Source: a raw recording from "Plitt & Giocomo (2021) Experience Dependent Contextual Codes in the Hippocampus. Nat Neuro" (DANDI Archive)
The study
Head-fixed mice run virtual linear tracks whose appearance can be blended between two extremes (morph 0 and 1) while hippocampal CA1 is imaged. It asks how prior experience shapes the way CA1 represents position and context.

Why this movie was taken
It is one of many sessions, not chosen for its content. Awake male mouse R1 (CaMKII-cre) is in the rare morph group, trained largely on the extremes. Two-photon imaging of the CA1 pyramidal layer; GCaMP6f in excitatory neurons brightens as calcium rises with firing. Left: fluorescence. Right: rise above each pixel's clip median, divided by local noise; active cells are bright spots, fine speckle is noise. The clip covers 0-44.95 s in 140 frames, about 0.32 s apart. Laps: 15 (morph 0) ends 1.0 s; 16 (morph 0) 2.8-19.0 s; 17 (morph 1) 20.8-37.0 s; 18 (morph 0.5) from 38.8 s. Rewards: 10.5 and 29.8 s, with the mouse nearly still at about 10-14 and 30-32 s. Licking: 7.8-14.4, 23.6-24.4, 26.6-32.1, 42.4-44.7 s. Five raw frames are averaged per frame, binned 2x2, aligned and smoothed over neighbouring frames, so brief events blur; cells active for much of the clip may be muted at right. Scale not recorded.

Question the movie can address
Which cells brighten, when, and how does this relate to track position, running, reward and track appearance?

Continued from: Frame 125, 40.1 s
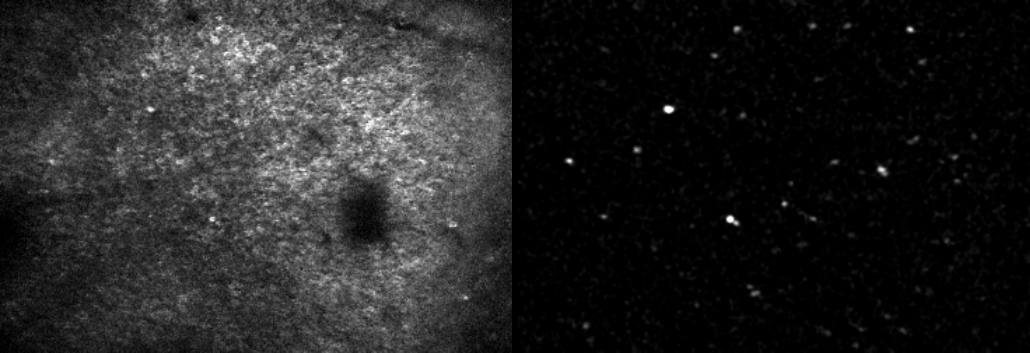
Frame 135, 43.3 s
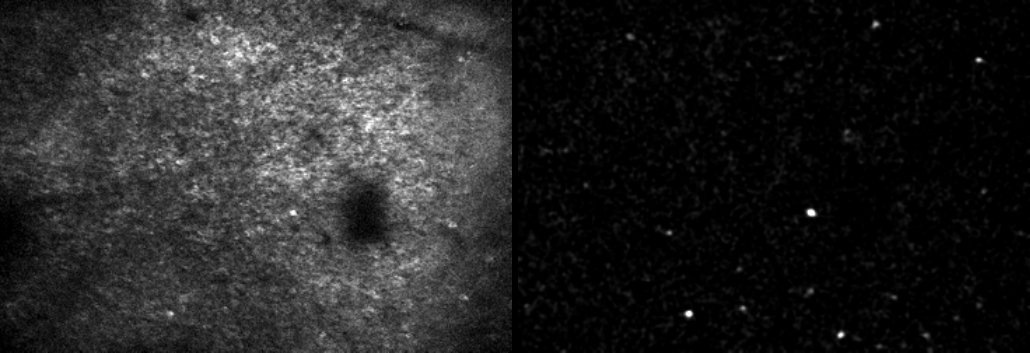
CA1 keeps passing activity between small sets of cells as the mouse runs on through the morph 0.5 track, and the handover continues across the start of licking at 42.4 s. The left-of-centre soma is nearly dark by 40.7 s and the upper-left one by 41.1 s, as two cells nearer the upper-left edge fire strongly and then fade by 41.7 s. An upper-left neuron and one right of the vessel briefly follow. By 42.4 s a lower-left soma and a bottom-edge cell have taken over. Both are still bright at 43.3 s, when a cell just left of the vessel flares strongly, probably in a spike burst.

Because smoothing blurs onsets, licking cannot be cleanly separated from approach position as the driver, but no broad recruitment accompanies it, unlike on lap 17. The lower-left soma fired on lap 17 near 25 s, also at about 170 cm, and peaked there after licking had stopped; position fits both laps better than licking. The cell left of the vessel was weakly active there near 200 cm. The two upper-left-edge cells and the bottom-edge cell had no counterpart on lap 17, so overlap with the morph 1 map is looser here than at the track's start. No reward has been recorded on this lap, so reward delivery cannot explain these signals.

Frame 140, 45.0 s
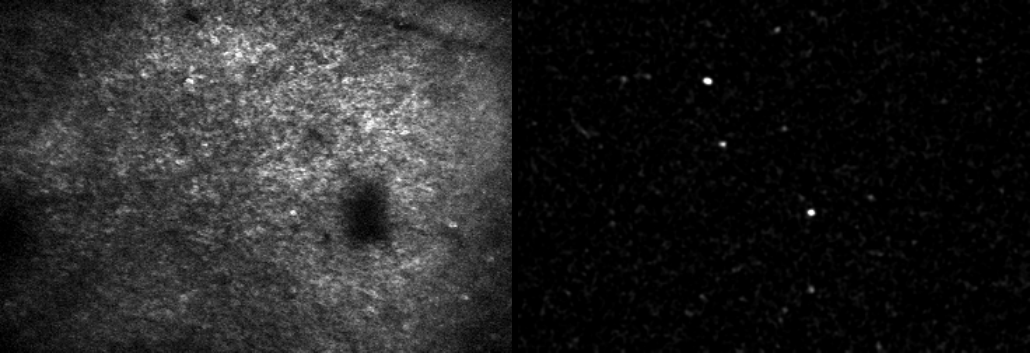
CA1 narrows to three clearly active cells as the clip ends, with handovers continuing while the mouse licks. The bottom-edge cell fades by 43.7 s and the lower-left soma by 44.3 s. A cell left of the upper centre rises abruptly at 44.3 s and stands out in raw fluorescence, probably after a spike burst, while a weaker neighbour below it builds gradually from 43.7 s. That neighbour is in the same place as the cell that fired on either side of the lap 17 stop, but here the mouse is near 200 cm rather than 270 cm, so its main firing has moved or it has a second field. The cell left of the vessel stays bright for over 1.6 s, so it probably keeps spiking.

Licking lasts until 44.7 s, so it neither sustains the fading cells nor obviously triggers the new ones; successive place fields remain likely. Earlier rewards came near 270 cm, so this activity is still well short of that site.

Across the clip, running turnover and quieting during both rewarded stops are clear. Cells recur at matching places on laps of the same morph, morph 0 and 1 share almost none, and the blend's first 200 cm look much more like morph 1. More laps are needed to show that this choice is reliable.

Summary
CA1 represents experience through small, changing sets of pyramidal neurons. Place-tuned inputs and inhibition let few cells fire at once, and GCaMP6f reports their calcium with a lag. Throughout this movie most of the layer stayed near baseline while scattered cells brightened and faded, often within one to two seconds. As the mouse ran lap 16 (morph 0), activity passed between such cells, including a strong burst near 8.7 s. The layer was nearly silent by 12.3–13.3 s, after reward; turnover resumed with movement from about 13.6 s. At 17.8–18.8 s many cells from the end of lap 15, also morph 0, fired again. Lap 17 (morph 1) followed a similar course with different cells: broader recruitment on approach at 27.5 s, thinning before reward, near silence around 31–32 s, then recovery. Gaps were mostly quieter, and some gap cells recurred. The morph 0.5 lap opened at 39.1–40.1 s with many of the cells that had opened lap 17, then diverged partly, ending with three clearly active cells.

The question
The movie answers much of the question, from few laps. Running gates activity: both rewarded stops quieten the layer (12.3–13.3 and 30.7–32.3 s), and turnover returns around movement. Reward is not needed for thinning, which began by 28.8 s, and the cells lit around the two rewards were different. Licking neither sustains activity (13.3 s) nor consistently recruits cells (26.6 versus 42.4 s). Track appearance selects the cells: at matching positions, laps 16 and 17 share almost none (population correlation near 0), whereas the morph 0 lap ends match (about 0.7). Lap 18 resembles lap 17 (0.47 over 200 cm) and not lap 16 (0.04), so this blend recruited much of the morph 1 map. Position coding is supported by recurrence on same-morph laps, but time and speed still covary with it.

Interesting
1. The blend fell largely on one side. Of 29 strongly active lap 18 cells, 13 fired within 30 cm of the same position on lap 17 and none did so on lap 16. Carry-over from the preceding lap is an unlikely cause, since laps 16 and 17 share almost nothing. I am fairly confident of the overlap, less of its cause. In another rare-morph mouse's clip, a blend lap following two morph 1 laps matched neither, so many blended laps are needed to learn when each map is chosen.

2. One lower-right cell fired just before or at all three track starts (2.6, 20.7, 38.8 s) whatever the morph, and also at 37.5 s. It may code the gap or the approach to a new lap. Confidence is moderate; varying the gap length would separate these.

3. A process beside the lower-right corner soma brightened with it at 8.7 s and was nearly dark by 9.4 s, while the soma was still lit at 11.0 s. Bursts may invade dendrites that clear calcium faster. I am moderately sure of the timing, less of the cause. Faster, unaveraged imaging of dendrite and soma, with voltage recording, would test for plateaus.

